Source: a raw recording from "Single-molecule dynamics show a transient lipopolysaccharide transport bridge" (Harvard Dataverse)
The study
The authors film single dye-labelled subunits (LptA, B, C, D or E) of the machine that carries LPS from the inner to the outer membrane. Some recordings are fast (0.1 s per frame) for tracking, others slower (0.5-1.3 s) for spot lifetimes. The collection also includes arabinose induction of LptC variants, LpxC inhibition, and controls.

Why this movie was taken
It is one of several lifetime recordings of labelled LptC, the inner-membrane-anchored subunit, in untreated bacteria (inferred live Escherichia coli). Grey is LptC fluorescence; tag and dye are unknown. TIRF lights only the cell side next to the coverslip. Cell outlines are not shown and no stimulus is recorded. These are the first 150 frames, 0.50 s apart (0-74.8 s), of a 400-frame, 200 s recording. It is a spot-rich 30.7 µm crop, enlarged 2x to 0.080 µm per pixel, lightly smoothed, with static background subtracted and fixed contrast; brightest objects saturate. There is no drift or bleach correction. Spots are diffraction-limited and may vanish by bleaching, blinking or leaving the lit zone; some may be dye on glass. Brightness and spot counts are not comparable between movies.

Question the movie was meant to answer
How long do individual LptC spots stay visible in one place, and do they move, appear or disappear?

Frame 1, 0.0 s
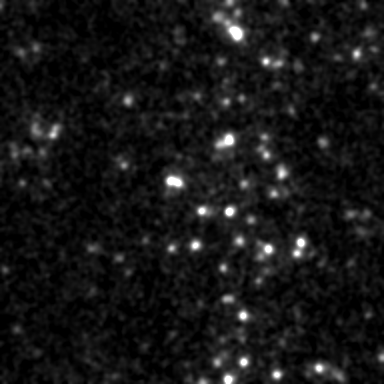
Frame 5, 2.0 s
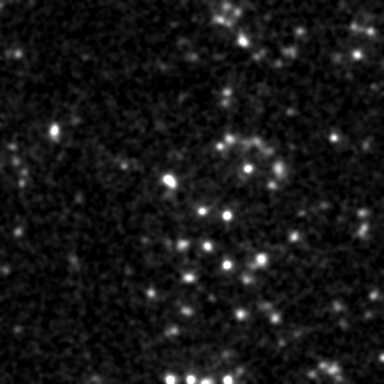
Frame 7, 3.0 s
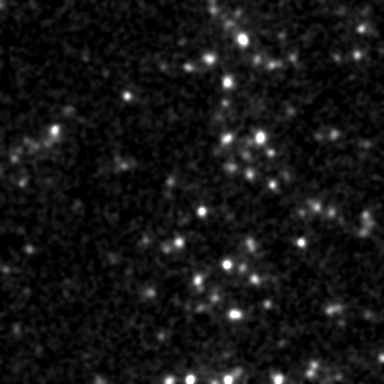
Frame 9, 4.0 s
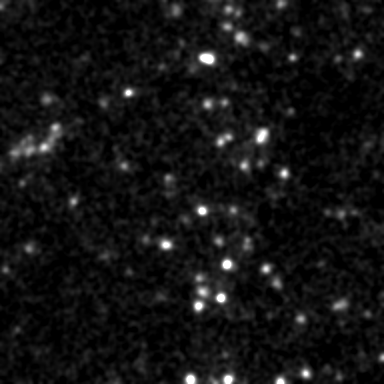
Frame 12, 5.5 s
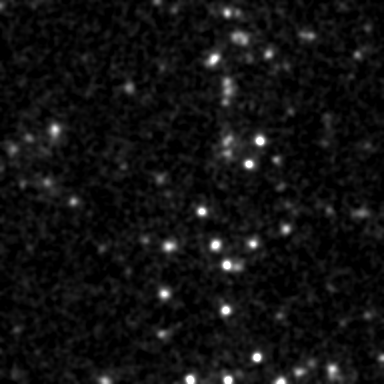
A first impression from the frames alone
The 39 s central hold sits in a gap that mobile LptC hardly ever enters. Frames: in the sampled panels, almost no other bright spot or haze comes within about 1.5 µm of the upper central spot while it is lit. After it fades near 39.7 s, its surroundings stay empty to 74.8 s, apart from a faint remnant at the site. The lower-right hold and the hold above it are crossed repeatedly by mobile LptC. Knowledge: docked LptC in a living membrane should share that membrane with diffusing LptC. Inference: where mobile LptC travels can stand in for the missing cell outlines. On that test this hold is probably dye or debris on glass, or a cell edge barely lit by TIRF, while the lower-right hold remains a better docking candidate. This separates holds the notes treated as equally ambiguous.

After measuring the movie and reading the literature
Isolated long-lived LptC spot probably lies outside cells
One bright spot that stays put for about 39 seconds lies in a gap where no clearly detected moving LptC was seen in 75 seconds, so it is most likely label or debris on the glass rather than LptC docked in a living cell, although this field has no cell outlines to prove it.

The deciding test, a cell outline at this spot, cannot be run: this field has none, and the last 250 frames are unavailable. What follows concerns one spot.

LptC is anchored in the inner membrane, so docked LptC should share its cell with diffusing LptC (established knowledge). The spot at (202,211) is lit from frame 1 to about 39 s, with a dim remnant. No other localisation falls within 1.5 µm in 75 s at any of three thresholds, against 52-67 around the lower-right hold. At a looser threshold six near-noise events lie nearby, and at the lowest one the neighbourhood looks ordinary. After the fade the ring at 1.0-1.5 µm is quieter than 500 random positions. Such gaps are common: over a quarter of random positions are as empty.

Is mobile LptC a fair substitute for outlines? In the one phase movie, complete emptiness occurs at 1.3% of in-cell and 28% of off-cell positions. There, 8 of 8 holds classed outside the footprint were outside the outlines, and 6 of 7 classed inside were inside. Static spots outside cells are therefore seen directly in that movie. In the other movies they are inferred from the footprint.

Off-footprint holds more often pre-exist filming: 18/38 against 19/100 over five movies, p=0.002 stratified by movie, though spots are not independent. The target does too. Its wings decline irregularly while the lower-right hold ends within two frames; this fits several dyes or defocus.

Against this, the target is unusually bright for its class: only 6 of 41 bright holds are off-footprint. One phase body was nearly dark, and 26% of phase area lies outside the footprint. I therefore put label or debris on glass at about 85% and a dark cell at about 12%. A visible cell's edge is unlikely. What the object is, and why it faded, is untested. The lower-right hold is a better candidate only as a ranking; docking was not tested.

The counts come from single frames, so averaging did not create the gap; background over-subtraction could darken it slightly.

The source paper could not be opened. The nearest opened paper, PMC6372142, already counts off-cell dye in labelled E. coli and links it to apparently immobile tracks; PMC3774629 shows the bias from glass-bound dye. All that is left as new is the application to this spot. In practice, unmasked lifetime movies can include such spots, though lifetimes of the two classes did not clearly differ here.

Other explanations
Dark or poorly lit cell (raised from the glass, or with few labelled LptC) holding docked or clustered LptC: about 12%. For: a nearly dark body exists in the phase movie, and bright holds are usually in the footprint (35 of 41 are not classed outside it). Against: 1.3% of in-cell positions look this empty and no rod-shaped haze is seen.

Edge or pole of a visible, normally lit cell: about 2%. The nearest footprint is 1.5 µm away; the reader's 'cell edge' would need an otherwise invisible cell.

Undersampling, threshold or background-subtraction gap: about 1%. The zero count holds at three thresholds, and the same measurement finds 52-67 localisations around the lower-right hold.

Lower-right hold as better docking candidate: a ranking only. It is at the footprint edge, reappears during filming and ends abruptly; docking was not tested.

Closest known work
PMC6372142 (opened), the nearest: compares photoactivatable proteins and Halo dyes in live E. coli, counts localisations outside cells seen in transmitted light, finds they fall with washing, and attributes 1% apparently immobile tracks to residual fluorescent background. Same: off-cell dye imitating immobile molecules in bacteria. Differs: real outlines, short exposures, not LptC. Left as new: only the application to this one LptC spot, with the mobile footprint as a stand-in for outlines.

PMC3774629 (opened): dyes bound to the substrate give immobile spots that bias TIRF tracking; immobile spots cannot simply be ignored. Mammalian cells.

PMC3458086 (opened): the same problem across glass coatings, mammalian cells.

PMC6491441 (not opened; listing): says brightfield is insufficient for accurate contours of small bacteria; a possible relative of the footprint idea, so no novelty is claimed for it.

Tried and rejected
The lowest threshold (99.9th percentile of dark pixels) filled the field with noise and gave 39 localisations around the target; replaced by thresholds 1.3-2.0 times higher, which all give 0. Lifetimes did not separate the classes in the main movie: medians 48 frames inside, 39 outside. Brightness does not mark the target as typical off-footprint dye. The faint speck near (213,214) was too dim to interpret.

Could processing have made the gap? Projection only displayed it; the counts come from single frames. Over-subtraction of the static background under the once-bright spot could darken its ring slightly, but would not remove bright passing molecules. Saturation hides brightness steps at the centre. Only the first 150 of 400 frames and a crop were seen, so later visitors are unknown.

